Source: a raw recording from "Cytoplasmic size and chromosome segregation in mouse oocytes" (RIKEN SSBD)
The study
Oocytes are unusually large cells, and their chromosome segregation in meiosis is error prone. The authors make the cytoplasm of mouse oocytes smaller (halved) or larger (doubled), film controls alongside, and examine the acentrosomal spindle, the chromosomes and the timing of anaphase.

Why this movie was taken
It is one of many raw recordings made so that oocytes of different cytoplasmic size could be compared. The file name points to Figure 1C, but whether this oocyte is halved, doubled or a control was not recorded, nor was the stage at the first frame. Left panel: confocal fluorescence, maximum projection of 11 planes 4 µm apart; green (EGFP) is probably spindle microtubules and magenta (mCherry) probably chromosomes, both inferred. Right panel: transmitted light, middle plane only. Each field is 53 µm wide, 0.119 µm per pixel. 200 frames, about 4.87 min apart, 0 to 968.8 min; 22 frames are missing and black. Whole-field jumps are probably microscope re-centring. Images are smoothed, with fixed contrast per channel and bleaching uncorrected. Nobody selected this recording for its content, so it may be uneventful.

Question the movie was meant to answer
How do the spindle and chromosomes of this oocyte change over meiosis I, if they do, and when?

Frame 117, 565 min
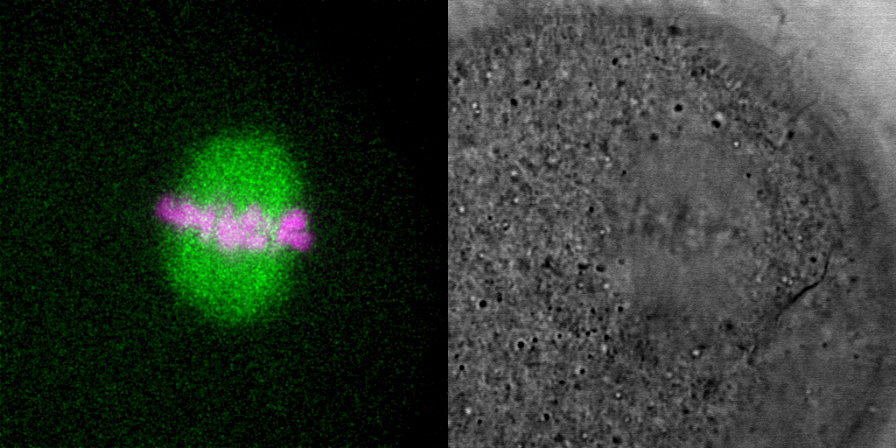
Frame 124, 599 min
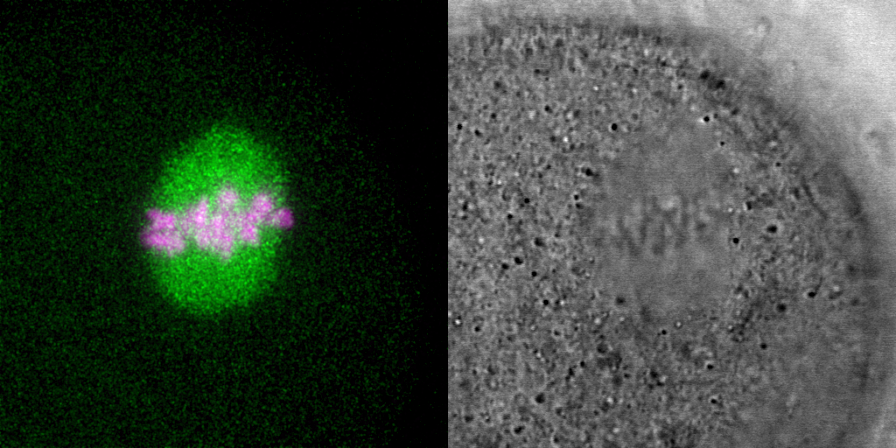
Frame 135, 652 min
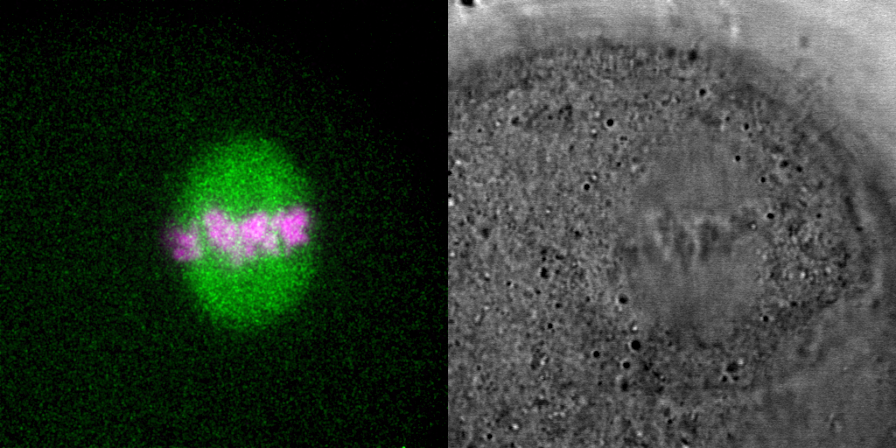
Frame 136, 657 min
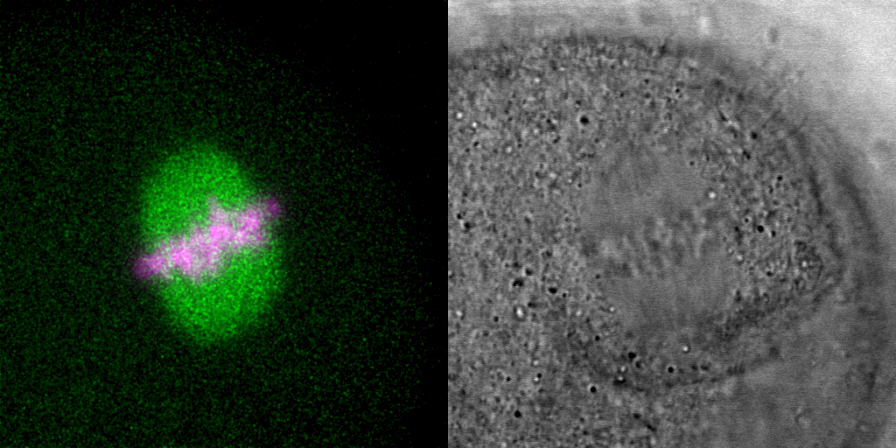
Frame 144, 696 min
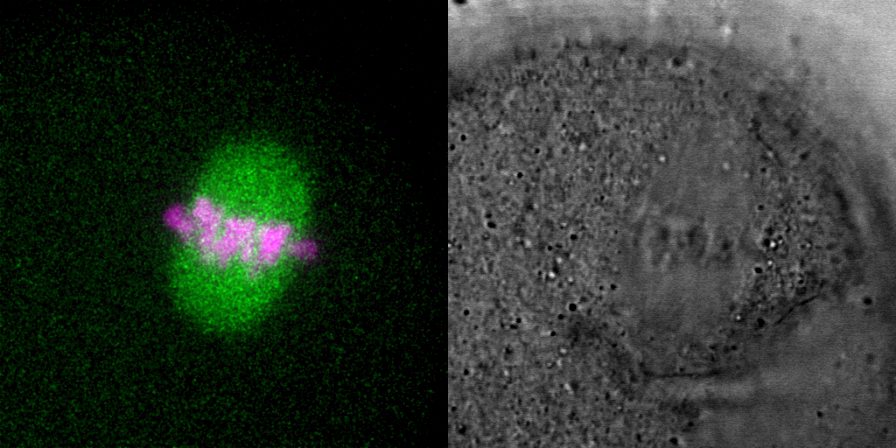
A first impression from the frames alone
A long one-sided cleft sets off a spindle-containing lobe although anaphase never starts. Seen: the sharp contour is short at 565 min (very roughly 10 µm). By 716-798 min it is a long line (very roughly 35 µm) running under the spindle and ending inside the granular cytoplasm. By 823-969 min a granular lobe holds the spindle, bounded by this line, the outer surface and a darker zone on the inner side. Established: chromatin near the cortex of mouse oocytes can induce an actin cap and myosin ring, and furrowing normally follows anaphase. Inference: this may be a furrow-like or protrusion response to the nearby chromosomes without chromosome separation, starting about when the bivalents first align. Retraction of the oocyte from its zona, a passive fold, or a manipulation scar are strong alternatives, because a smoother area is already faintly visible there at about 385-414 min.

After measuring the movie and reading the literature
Spindle-side surface line, perhaps filmed off the cell's middle
In one egg cell of four filmed, a dark curved line really does appear beside a spindle whose chromosomes never separate, but the picture was probably taken away from the cell's widest level, so the line may be the edge of a bulge cut by that plane rather than a furrow that grew.

What cannot be tested comes first: transmitted light has one plane, so no focal series can show whether the line is a groove or a surface crossing the plane, and there is no actin, myosin or membrane label.

This oocyte breaks down its nucleus at about 330 min, builds a spindle, aligns its chromosomes by about 560 min and shows no separation: the spindle stays one 19-24 µm object. The reader saw a sharp line grow beside it and set off a lobe.

The line is real, in one oocyte. A faint streak in frames 115-116 becomes sharp at 117. A line filter calibrated on earlier frames has a 5-6 µm false-positive floor and gives 20-24 µm median extents in frames 146-165, then about 8-12 µm; it missed the line in the early frames checked. Growth is not steady: the line is often faint in 122-144 and steps up across missing frame 145. Nor is it wholly one-sided: a short line lies on the opposite flank in frames 138-147.

The view has changed. With the nucleus intact the cell edge is crisp; from frame 68 it is a wide striated band, and a granule-poor area is present by frames 77-92. Projected EGFP reaches 80% of cytoplasm at about 6 µm depth early and 8.5-11 µm after frame 67; the other movies' main samples give 3.5 µm. I infer that the stack followed the spindle away from the cell's widest level, and that the line is probably the flank of a spindle-containing bulge in section. The fluorescence projection cannot have drawn the line, which is in the unprojected channel, but it prevents EGFP from telling cytoplasm from gap.

A direct check went against part of this. Edge width does not change when the line appears or strengthens, and line strength does not follow it frame by frame. Strength rises as the spindle swings from 13° to 33°, and follows tilt overall (rho 0.37) but not between adjacent frames (0.10). Focus explains the setting, not the timing. Granules on both sides of the line's inner end suggest a true step. I therefore put the section reading at only 50%, with a fold or scar at 25% and a chromosome-driven furrow at 20%.

It repeats in 0 of 3 other movies. The undivided one keeps a smooth convex edge, but all have sharp edges and do not reproduce this view.

Nearest in print, Wei et al. report that metaphase spindles do not induce protrusion even after long cortical dwell (PMC6168559). What would be new is a lasting lobe without anaphase, in one oocyte, shape unproven. The source abstract says nothing of it; the full paper was unavailable.

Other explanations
1. Furrow-like ingression or protrusion driven by nearby chromosomes in metaphase I, about 20%. For: it hugs the spindle, appears about when chromosomes align, strengthens as the spindle turns, ends among granules, and is not explained by the focus measures. Against: no steady deepening; 1 of 4 oocytes; none in undivided other2; metaphase spindles reported not to induce protrusion. Missing tests: actin, myosin and membrane labels, inhibitors.
2. Passive fold, retraction from the zona, or manipulation scar, about 25%. For: the granule-poor area precedes the line, EGFP is lower there than at the top edge at equal depth, and the outer contour stays rounded. Against: the line follows the spindle outline. Whether it pre-existed outside the plane is untestable; treatment of this oocyte is unrecorded.
3. Pure image artefact (noise, scaling, splicing), under 5%: it persists over many frames and exceeds the earlier baseline.

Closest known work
Nearest: PMC6168559 (Wei 2018, passages read). Same: mouse MI oocytes, spindle at the cortex, protrusion. Differs: there protrusion follows Cdk1 inactivation and anaphase onset, and metaphase spindles do not induce it after long cortical dwell; it also cites earlier claims of protrusion in metaphase I with a parallel spindle, and reports small transient protrusions in 3 of 16 nocodazole-treated oocytes. Left as new, if real: a lasting lobe-like outline without anaphase, in one oocyte.
PMC7341875 (passages read): unilateral ingression deep in the oocyte that looks like a bulge; differs: after anaphase onset, in Nampt- or Mos-depleted oocytes.
PMC3179692 (passages read): cap protrusion and unilateral furrow with spindle rotation; differs: activated MII eggs in anaphase.
PMC3690527 (passages read): N-WASP and actin cap when the MI spindle reaches the cortex, protrusion at anaphase; no metaphase cleft in the passages read.
PMC8448345 (not opened; abstract): MII spindle rotation.

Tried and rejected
Two line detectors failed: one found almost nothing even where the line is obvious, one joined granules over the whole search area. Circle fits were unstable (R 0-49 µm) and that run crashed before the other movies. The frame-by-frame test of focus against line strength came out negative, but uses an EGFP edge proxy and noisy filter values. EGFP cannot separate cytoplasm from gap in a 40 µm deep projection. The line filter was not validated on other movies.

